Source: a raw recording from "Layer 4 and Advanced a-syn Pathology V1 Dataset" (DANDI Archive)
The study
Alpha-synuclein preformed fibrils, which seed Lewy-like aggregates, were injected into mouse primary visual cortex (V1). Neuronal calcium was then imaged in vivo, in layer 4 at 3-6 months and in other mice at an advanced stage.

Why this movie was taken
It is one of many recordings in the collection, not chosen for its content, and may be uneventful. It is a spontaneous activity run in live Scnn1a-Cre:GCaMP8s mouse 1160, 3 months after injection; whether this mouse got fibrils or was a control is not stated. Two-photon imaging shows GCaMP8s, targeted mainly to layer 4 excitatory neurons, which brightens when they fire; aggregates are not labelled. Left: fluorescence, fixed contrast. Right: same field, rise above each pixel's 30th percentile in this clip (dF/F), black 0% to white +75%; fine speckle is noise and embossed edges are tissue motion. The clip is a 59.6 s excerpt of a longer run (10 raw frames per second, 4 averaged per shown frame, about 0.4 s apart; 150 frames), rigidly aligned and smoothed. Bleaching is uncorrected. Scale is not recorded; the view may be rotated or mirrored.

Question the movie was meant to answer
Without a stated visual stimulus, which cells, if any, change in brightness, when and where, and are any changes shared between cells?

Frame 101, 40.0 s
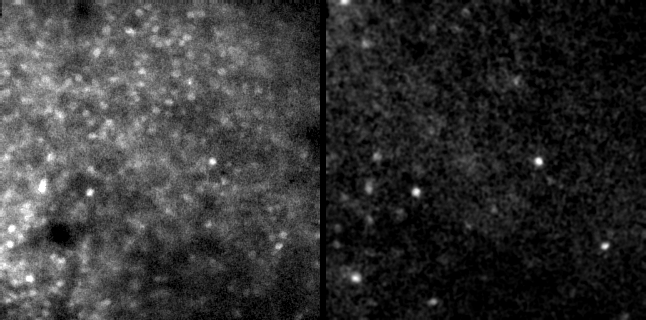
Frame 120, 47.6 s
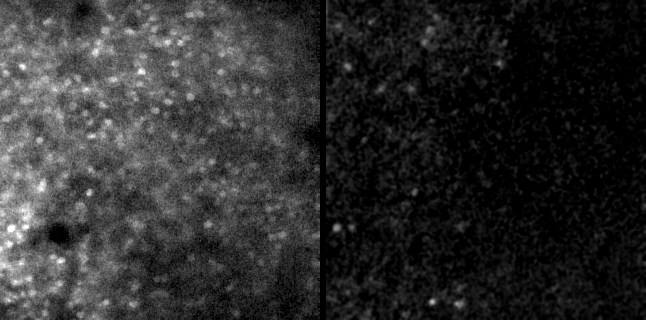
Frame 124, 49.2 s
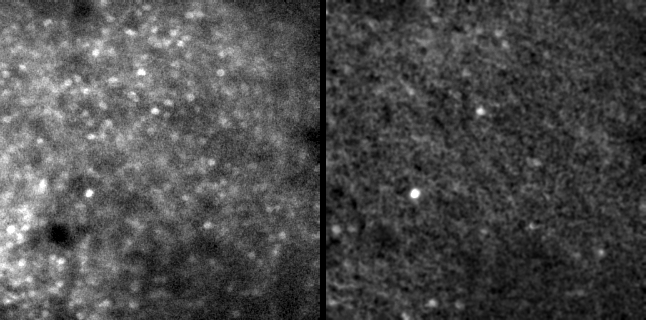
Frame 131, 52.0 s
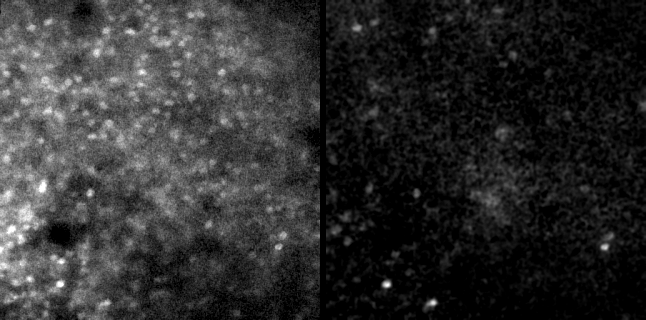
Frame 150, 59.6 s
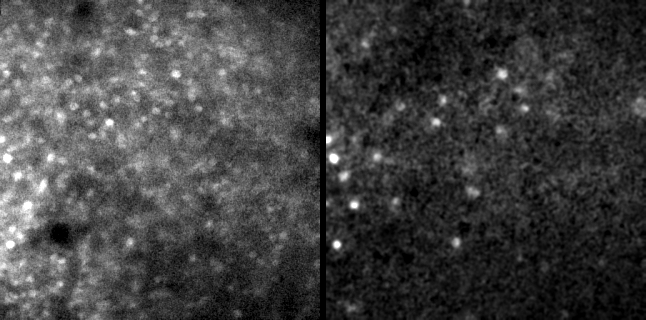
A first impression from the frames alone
The same three neurons appear to be co-active twice, each time after a movement while the field is unusually dark. Seen: at 42.4 s three somata are raised together. By position, the same three are raised again at 54.4 s and stay up to 59.6 s, joined by others. The cell level with the vessel also fires without the other two at 21.6-25.2 s, and is raised before them from about 40.4 s, so membership looks conditional. Both joint episodes come within a few seconds of tissue movement (39.2 and 53.2 s) and during or just after a deep field-wide trough (41.2 and 54.4 s). The notes describe both episodes but do not say the cells repeat. Established: cortical neurons can re-form co-active ensembles without a stimulus. Inference: this may be a small ensemble released after movement, when background input falls. Two other movements (2.8 and 9.2 s) did not visibly recruit it, and two recurrences can be chance.

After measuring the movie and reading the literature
Two neurons brighten together twice; third does not
In one minute of recording from one mouse's visual cortex, two of the three named neurons brightened together twice while other cells rose and fell with them, but this is no more than the cells' general tendency to fluctuate together would produce, and the third cell was already bright before the first event.

First, the test that went against the idea. If a special group of cells re-formed twice, the repeat should exceed what the cells' usual shared fluctuation gives. It does not: the best match between two moments in the clip is 0.70, and surrogates that keep each cell's rhythm and all correlations reach a median of 0.68 (p=0.34). The test is conservative, but no discrete recurring ensemble is shown. A focus change could not be tested directly, and no running, pupil, eye or screen record exists.

What is seen is narrower. Of the three named neurons, two (A and B) rise together in two of two episodes, half-rising at 41.6 and 53.6 seconds. Their raw light rises, so a darker background is not the cause. The third, C, switched on at 21.6 seconds and stayed raised, with dips, until about 47 seconds; it starts afresh with the others in one of two episodes. A and B are the best-correlated of 31,866 pairs, yet 773 of 5,150 active pairs are as extreme by the time-shift test.

The trigger fails or is weak. A and B follow two of six movements, with a chance of about 0.07 to 0.14 depending on the window. Equally dark moments at 32.8, 15.6 and 44.8 seconds lack them.

Seven of 253 cell regions rise in both episodes, eleven fall in both and one changes sign. This shared change survives removing the named cells, local smoothing and spatial thinning, and exceeds shifts of single cells or whole blocks (p=0.005 each). So activity truly co-varies across the field. In the five other movies opened, five exceed single-cell shifts, four exceed block shifts, and none exceeds the covariance-keeping surrogate; four of them are grating runs.

A focus change or slow drift remains at about one in five. For it: a faint image change recurs far from active cells, and ten or eleven of the eleven falling cells were not yet falling before the movements. Against it: the change ramps and fades over seconds, without displacement at 41-44 seconds, and onsets are staggered. Averaging four frames hides order below 0.4 seconds, clipping hides amplitudes, and the one-minute excerpt leaves only two events.

Recurring co-active cells in spontaneous visual cortex, including cells that fall with running, are known in layer 2/3 (PMC8376248), and movement effects in layer 4 have been measured (PMC5030095). Little is new here: one more example, in one mouse of unknown treatment. The dataset record reports no such result and no source paper was found. Nothing can be said about synuclein.

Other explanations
1) Focal (z) displacement or slow axial drift, about 20%. Cannot be tested directly: no z reference stack. For: a weak image change recurs in pixels >12 px from active cells (r=0.23; control 95th percentile 0.08); cells rise and fall together across the field; none of the 11 both-falling cells was already falling before 39.2 s and only 1 before 51.2 s by my criterion, so the earlier reading of the falls as ordinary decays holds at best for single traces. Against: ramps over about 3 s and fades with no displacement at 41-44 s; staggered onsets (39.6-41.6; 53.6-56.4 s); lateral residual <=0.2 px.
2) Chance overlap with no real covariation, about 5%: against it, cell- and block-shift p=0.005.
3) Movement- or gaze-linked switch of spatial pattern, about 8%: 2 of 6 movements; chance 0.07-0.14.
4) A specific three-cell ensemble released in the dark field, about 2%: C joins afresh 1 of 2; deeper troughs fail; 43 triples with two joint epochs exist (shifted median 19-20).
5) Contrast or display scaling, <2%. Edge padding affects A only around 53.2 s.

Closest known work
Nearest, opened in passages: PMC8376248, recurring spontaneous ensembles in awake mouse visual cortex layer 2/3, with cells of positive and negative locomotion correlation. Same: co-active cells recurring without gratings. Differs: layer 2/3, measured running, days of data. Left as new: essentially nothing beyond one more example, in a layer-4-targeted line, of co-varying cells.
PMC5030095 (opened): locomotion effects in V1 layers 2/3 and 4 depend on context; excitatory cells largely unresponsive in darkness; no repeated patterns in the passages read.
PMC8643497 (opened): PFF mice, somatosensory layer 2/3, higher whisking-related activity and correlation; other area and a group comparison, which is impossible here.
PMC7318612 (opened): z-motion in V1; states somata about 10 um wide change relatively little for a few microns.
PMC11785254 (opened by keyword): PFF hyperexcitability; not this phenomenon.
PMC11015011 (not opened, abstract): onsemble/offsemble cells under visual stimulation.

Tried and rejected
Corrected after review: my first conclusion that the field-wide repeat beats a search-corrected null rested on independent cell shifts, which destroy normal correlation; the covariance-keeping surrogate does not support a special recurrence. Dimmer background: rejected. Trough as trigger: rejected. Three-cell unit: rejected for episode one. Lateral shift: rejected. First quiet-pixel test (r=0.385) shared reference frames and masked narrowly; replaced by checks. Projection jumps at 46.0 and 51.2 s are edges of the template's own window. Hypergeometric overlap ignores serial correlation; not used. Window choice changes the best repeat from r=0.59 to 0.69 and its times from 40.0/52.0 to 42.0/54.4 s. Could processing create it? Rigid alignment and 4-frame averaging can blur movement and hide order within 0.4 s, so the coincidence of A and B is known only to about that; the fixed-percentile dF/F panel was not used for the numbers; 8-bit clipping flattens bright cells; the 60-s excerpt limits events to two. None of these would by itself make two separate somata rise in raw light twice.

